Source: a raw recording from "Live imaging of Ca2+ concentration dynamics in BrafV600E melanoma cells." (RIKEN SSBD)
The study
The authors ask what triggers Ca2+ transients in mouse tumour cells, used as a proxy for prostaglandin E2 secretion. They film tumours in living mice and cultured melanoma cells.

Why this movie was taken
It is one of a set of 3-minute recordings of parental or Tbxa2r-knockout (no thromboxane A2 receptor) cells, taken in sequence in six dishes as medium, then receptor agonists, were added. Here, serum-starved parental BrafV600E mouse melanoma cells received 10 nM I-BOP, a thromboxane A2 receptor agonist. The addition time is not recorded (inferred: around the start); a medium-only step came about 4 min before, with no recorded washout. Wide-field, 40x; 19 frames about 10 s apart (4 s exposure), 0 to 180 s; 0.568 µm per pixel; binned and lightly smoothed. Left: GCaMP6s in grey, brighter when cytosolic Ca2+ rises. Right: dF/F, black (0) through red and yellow to white (1 or more). Baseline is each pixel's 20th percentile over the movie, with field-wide changes subtracted, so a rise lasting throughout is hidden; movement and focus shifts also appear.

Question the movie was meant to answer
Does cytosolic Ca2+ in parental cells change during recording with 10 nM I-BOP, and if so where and when?

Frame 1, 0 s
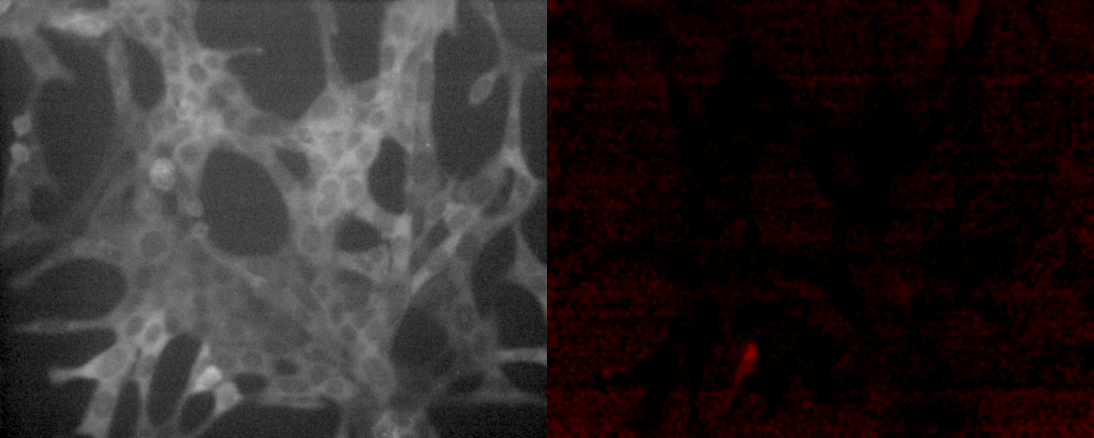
These are BrafV600E mouse melanoma cells growing as a network of crowded strands and slender processes around cell-free gaps. Their GCaMP6s fills the cytosol and largely spares the nuclei, so many cells look like rings around a darker nucleus. I-BOP mimics thromboxane A2. In other cells its receptor, Tbxa2r, mainly couples through Gq to phospholipase C, whose product IP3 opens Ca2+ channels in the endoplasmic reticulum; entry across the plasma membrane can prolong the rise, and pumps then clear it. Cytosolic Ca2+ can in turn activate phospholipase A2, which frees arachidonic acid for prostaglandin E2 synthesis, hence its use as a proxy for secretion. The experiment asks whether 10 nM agonist drives this pathway in parental cells; the knockout cells test whether Tbxa2r is needed.

For now the population is near its own baseline, with dF/F close to zero across the dense strands, including the enlarged central region. One elongated cell bordering a gap in the lower strands stands out with a modest dF/F rise along its length, possibly a spontaneous transient, an early response or simply movement. Cells that look brighter in raw GCaMP6s need not hold more Ca2+, since expression and thickness also differ. With addition time unknown, this is not a certain pre-agonist state.

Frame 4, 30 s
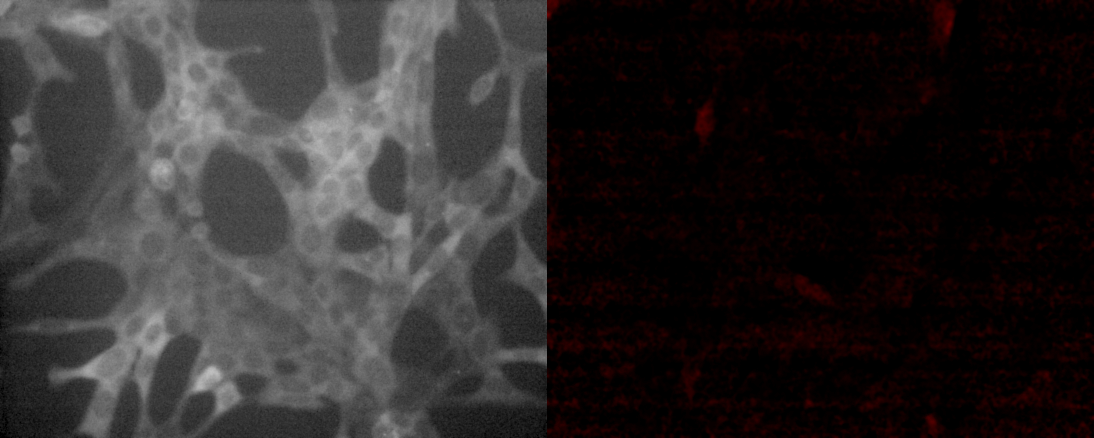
Individual melanoma cells are producing brief, out-of-step Ca2+ rises while most of the population stays at baseline. The elongated cell by the lower gap dims by 10 s and is back to baseline by 20 s, with its outline in place. That favours the decay of a Ca2+ transient over movement, as pumps clear the cytosol.

At 20 s a stretch of the crowded central region, below the large gap, rises modestly. By 30 s its first part has faded and the signal lies farther along the same line, roughly 25 µm away, so Ca2+ release may be travelling along a slender cell or passing to a neighbour; 10 s sampling cannot separate these. A cell in the upper-left strand, already slightly raised at 10 s, strengthens by 30 s, as does one in the upper-right strand. A small cell at the lower edge of the network is raised at 20 and 30 s.

Such scattered, weak activity could be spontaneous, or receptor-driven IP3 release just crossing threshold in a few cells. It is not yet a coordinated agonist response. Raw brightness does step up across the whole field between 20 and 30 s, but the cell-free gaps brighten with the cells, so illumination is a likelier cause than a shared Ca2+ rise.

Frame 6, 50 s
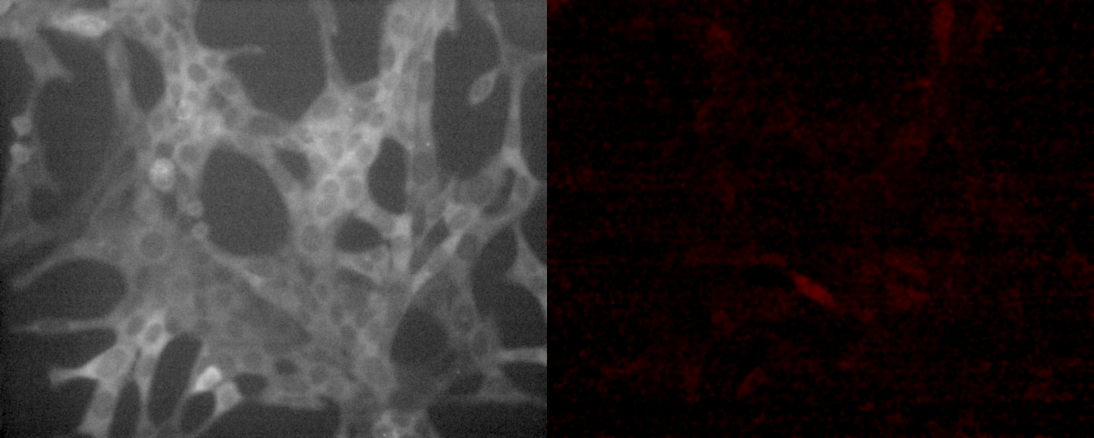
Ca2+ activity is still confined to a few melanoma cells, each with its own time course. The upper-left cell weakens by 40 s and is near baseline by 50 s, a brief transient that its pumps have probably cleared. The slender cell below the large gap instead strengthens through 40 and 50 s, so Ca2+ release or entry there still outpaces removal. Its signal now stays in place, so the shift suggested at 30 s has not continued as a travelling wave. The upper-right cell is strongest at 40 s and loses about half its local rise by 50 s, and the small cell at the lower edge also decays after 40 s, so both produce short transients.

By 50 s, fainter rises appear in a cluster to the right of the slender cell and along parts of the upper strands. These may be more cells beginning to respond, but they are close to the background. The whole field, cell-free gaps included, has brightened since 20 s, so imperfect subtraction could trace the thick strands. Sustained and brief signals side by side would fit uneven receptor–IP3 signalling, but spontaneous activity remains possible.

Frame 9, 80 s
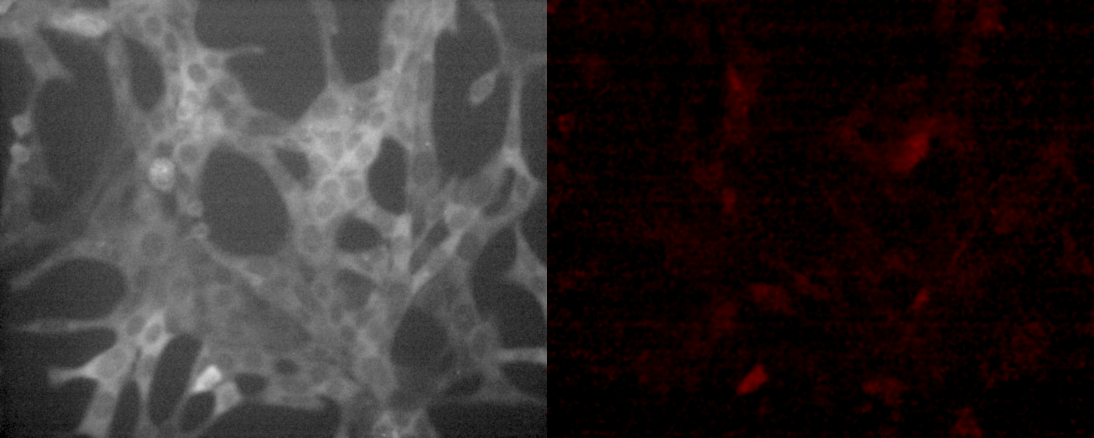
New melanoma cells become Ca2+-active one by one as earlier responders decline. The slender cell below the large gap is still clearly raised at 70 s and has fallen to about half its peak at 80 s, so removal now outpaces Ca2+ supply after some 50 s of elevation. A neighbour beside it rises faintly by 70 s, too weakly to show that the signal was passed on.

In the dense strand beside the oval gap to the upper right, a diffuse rise at 60 s becomes centred by 70 to 80 s on one elongated cell at the gap's edge, with weaker signal around it. A cell among the lower gaps climbs to a clear rise at 80 s, with raw GCaMP6s also brighter in an unchanged outline, which argues against movement. A cell in the dense upper-left strand follows at 80 s.

The faint rise along the strands is less secure, because the whole field, gaps included, is also brightest so far at 60 to 70 s. Staggered onsets in single cells would fit cells reaching their IP3 threshold at different times after weak Tbxa2r activation, but spontaneous firing could look similar. dF/F remains modest, with no field-wide wave.

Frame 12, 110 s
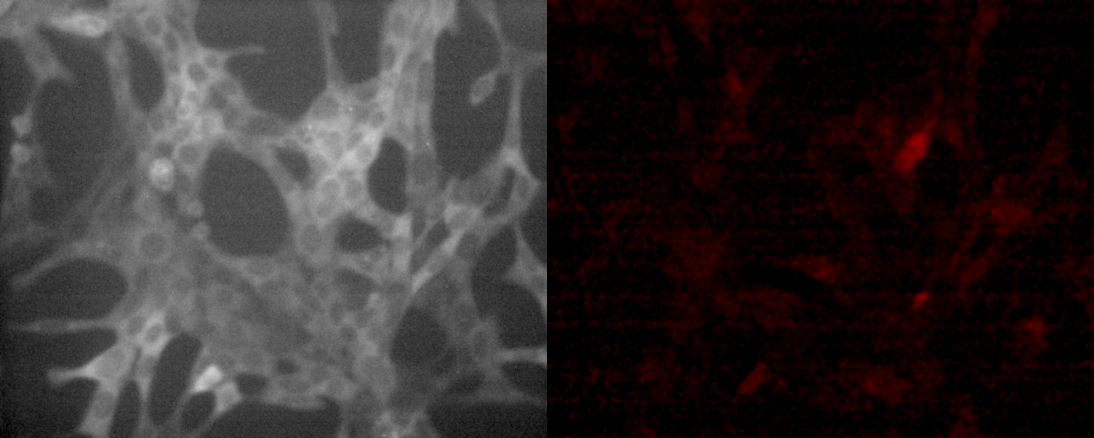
Ca2+ activity keeps moving from cell to cell rather than building into a shared response. In the dense strand beside the oval gap, the elongated cell at the gap's edge keeps climbing and is strongest so far at 100 to 110 s, while the diffuse signal around it subsides. Release or entry is therefore outpacing removal mainly in that cell. One small spot in the same strand, roughly 15 µm away, also rises at 100 and 110 s; it could be a neighbour responding, but it is too faint to show that the signal was passed on. The cell among the lower gaps peaked near 80 s and fades through 100 s, probably as pumps clear its cytosol, and a cell farther along the lowest strand has a short transient centred on 90 s.

Where the slender cell responded below the large gap, dF/F is now a dark band at or below baseline. This could be its resting level, a post-transient undershoot, a slight shift, or the field-wide subtraction. A small rise appears alongside it at 110 s, too late and weak to call transmission.

Cells in the right-hand strands rise faintly from 90 to 110 s, and one lower right becomes distinct at 110 s. Uneven, weak Tbxa2r–IP3 signalling still fits, as does spontaneous firing.

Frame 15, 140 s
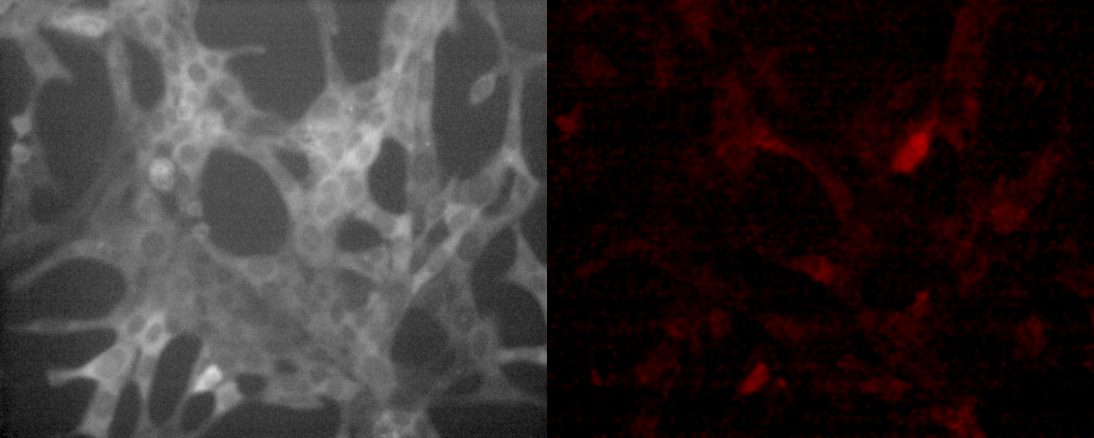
Some melanoma cells are holding Ca2+ up while others join, so activity is wider than at 110 s but still uneven. The elongated cell at the oval gap peaks near 130 s, about a quarter above baseline, and is still high at 140 s. It has been climbing since 50 to 60 s, so its rise has now lasted about 80 s. Its fixed outline favours continued release or entry outpacing the pumps. The small spot near it fades again after 120 s. The cell beside the former slender responder also holds its rise from 120 s, making it more than flicker, although its border with the dark band could still include slight movement. The cell among the lower gaps rises again from 120 s.

From 130 s, a rise appears in the strand above the large central gap, and by 140 s it follows the gap's upper-right margin. This may be Ca2+ along a stretched cell or its neighbours, but its close match to the gap edge means cell movement could contribute. Ten-second sampling gives no clear direction of spread.

Parts of the upper-right strand and lower-right border also rise. Prolonged signals fit Tbxa2r–IP3 release supported by Ca2+ entry, but do not exclude spontaneous activity.

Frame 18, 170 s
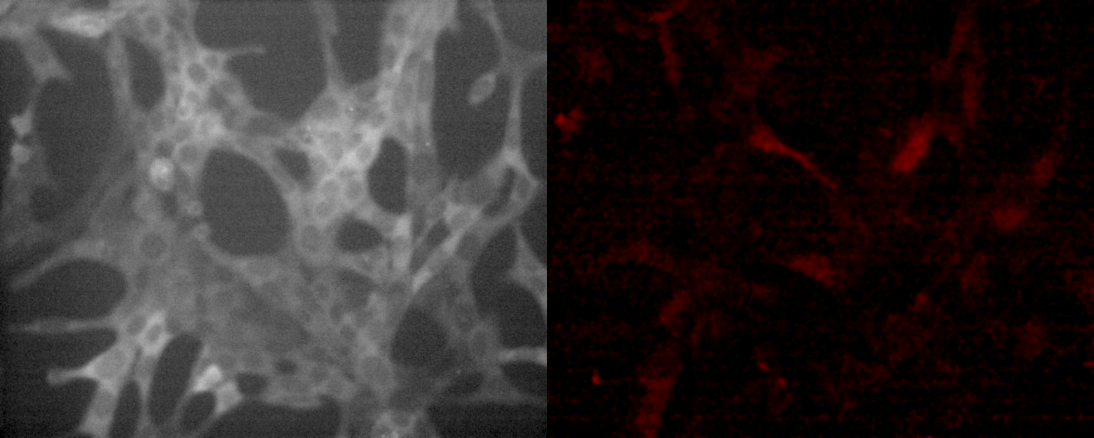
The melanoma population is still exchanging one set of Ca2+-active cells for another, with a few holding long plateaus. The elongated cell at the oval gap eases after 140 s but then levels off and remains clearly raised at 170 s, some 110 s after it began to rise. The cell beside the dark band also persists, so Ca2+ supply in both still roughly balances removal. In other cells, store-operated entry can sustain such plateaus; here that is a guess.

Above the large gap, the broad rise narrows by 160 s to one tapering cell body and its thin process, while the strand beyond it fades. This favours Ca2+ confined to one stretched cell over a spreading signal, though a slight shift of the process could add to it.

The cell among the lower gaps dims in raw GCaMP6s and is near baseline by 160 s, ending its second rise. A lower-left strand is raised by 170 s, as is an upper-left strand, too late to separate from flicker. Weak receptor drive and spontaneous firing both still fit.

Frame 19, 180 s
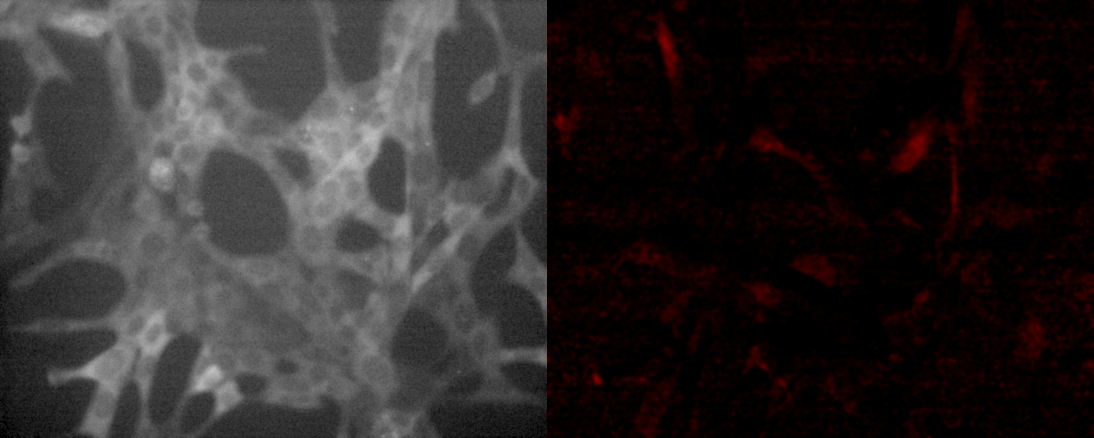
The melanoma cells end the recording still out of step. The lower-left strand and one patch in the right-hand strands weaken within 10 s, but the whole field, cell-free gaps included, also dims in this frame, so only part of that fall need be Ca2+ removal. Allowing for this dimming, the lower-left strand keeps over half its rise, and the thin process and cell body above the large gap hardly change. The cell at the oval gap and, more weakly, the one beside the dark band keep their plateaus.

The upper-left strand's rise roughly doubles, making flicker less likely, though it is narrow enough for a shifting edge to contribute. A new thin line along the oval gap's right margin probably reflects a cell edge or process moving, because it follows a subtly altered border in raw GCaMP6s.

Over three minutes, parental cells show modest, asynchronous transients and plateaus, with no visible field-wide wave. The slow brightening and final dimming shared by cells and gaps look like changing illumination; a small shared Ca2+ rise beneath them, or one lasting throughout, would be hidden. Nothing in the timing ties this activity to I-BOP or Tbxa2r.

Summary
GCaMP6s in these melanoma cells reports cytosolic Ca2+, which rises when release from stores or entry outpaces the pumps. In other cells, the thromboxane receptor couples through Gq, phospholipase C and IP3 to store release [PMC13039517].

Here, Ca2+ rose cell by cell. An elongated cell at a lower gap was raised at 0 s and back to baseline by 20 s. Upper-left, upper-right and lower-edge cells had short transients between 10 and 50 s. A slender cell below the large gap became active by 30 s, peaked at 50 s, fell to half by 80 s and was near baseline by about 100 s. A cell at the oval gap began to rise at 50 to 60 s, peaked near 130 s and stayed raised to 180 s. Another, beside the slender responder, held a weaker plateau from about 120 s. The set of active cells kept changing without a common peak. Responses stayed at about a quarter of baseline or less, without a visible field-wide wave. Release, sustained entry and pump clearance probably explain these time courses, but none was measured separately.

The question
Partly. Cytosolic Ca2+ very probably changes during the recording, but in scattered cells at different times. The strongest evidence is the oval-gap cell, where raw GCaMP6s brightens within a fixed outline. The slender cell at 50 s and the cell among the lower gaps at 80 and 140 s support this. Thin signals along gap edges, such as the line at 180 s, are less secure because movement can produce them.

The movie does not show that I-BOP caused these changes. The medium-only recording of the same dish has transients at least as strong, including one in the tapering cell above the large gap, and Tbxa2r-knockout cells with 100 nM I-BOP also have stronger ones, so scattered activity needs neither agonist nor receptor. The oval-gap cell was quiet in the medium-only recording, but one cell cannot carry the claim. In the other two parental dishes given 10 nM, activity was widest in the first minute and then subsided; this dish lacks that pattern. Raw brightness rises by about a tenth from 20 to 70 s and dips at 180 s, but cell-free gaps follow in proportion and similar swings occur without agonist, so illumination is likelier than shared Ca2+. Addition time is unknown, and a shared or lasting rise would be hidden. Prostaglandin E2 was not measured; in MDCK cells, its discharge needed larger rises, 1.5- to 2.1-fold with a different indicator [PMC10945702].

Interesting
1. Brief transients and a rise lasting about 120 s, still unfinished, occur in the same population. Cells may differ in Tbxa2r level, store content or store-operated entry. I am fairly sure that durations differ, but not why. Removing external Ca2+ or blocking Orai channels, with receptor levels measured per cell, would test this.

2. The cell among the lower gaps peaks near 80 s, fades by 100 to 110 s, is raised again at 120 to 140 s, and falls by 160 s. This could be a slow Ca2+ oscillation. Confidence is low to moderate, because there are only two rises and slight movement is possible. Longer, faster imaging with a Ca2+-insensitive reference protein, with and without phospholipase C inhibition, would test it.

3. The slender responder becomes a dark band as the cell beside it brightens. The band stays level from 110 to 180 s, near that site's quiet level in the medium-only recording, so return to rest is likelier than an undershoot; a small shift of the strand remains possible. Confidence is low. A membrane marker and reference protein would separate these; gap-junction block would test signal transfer.

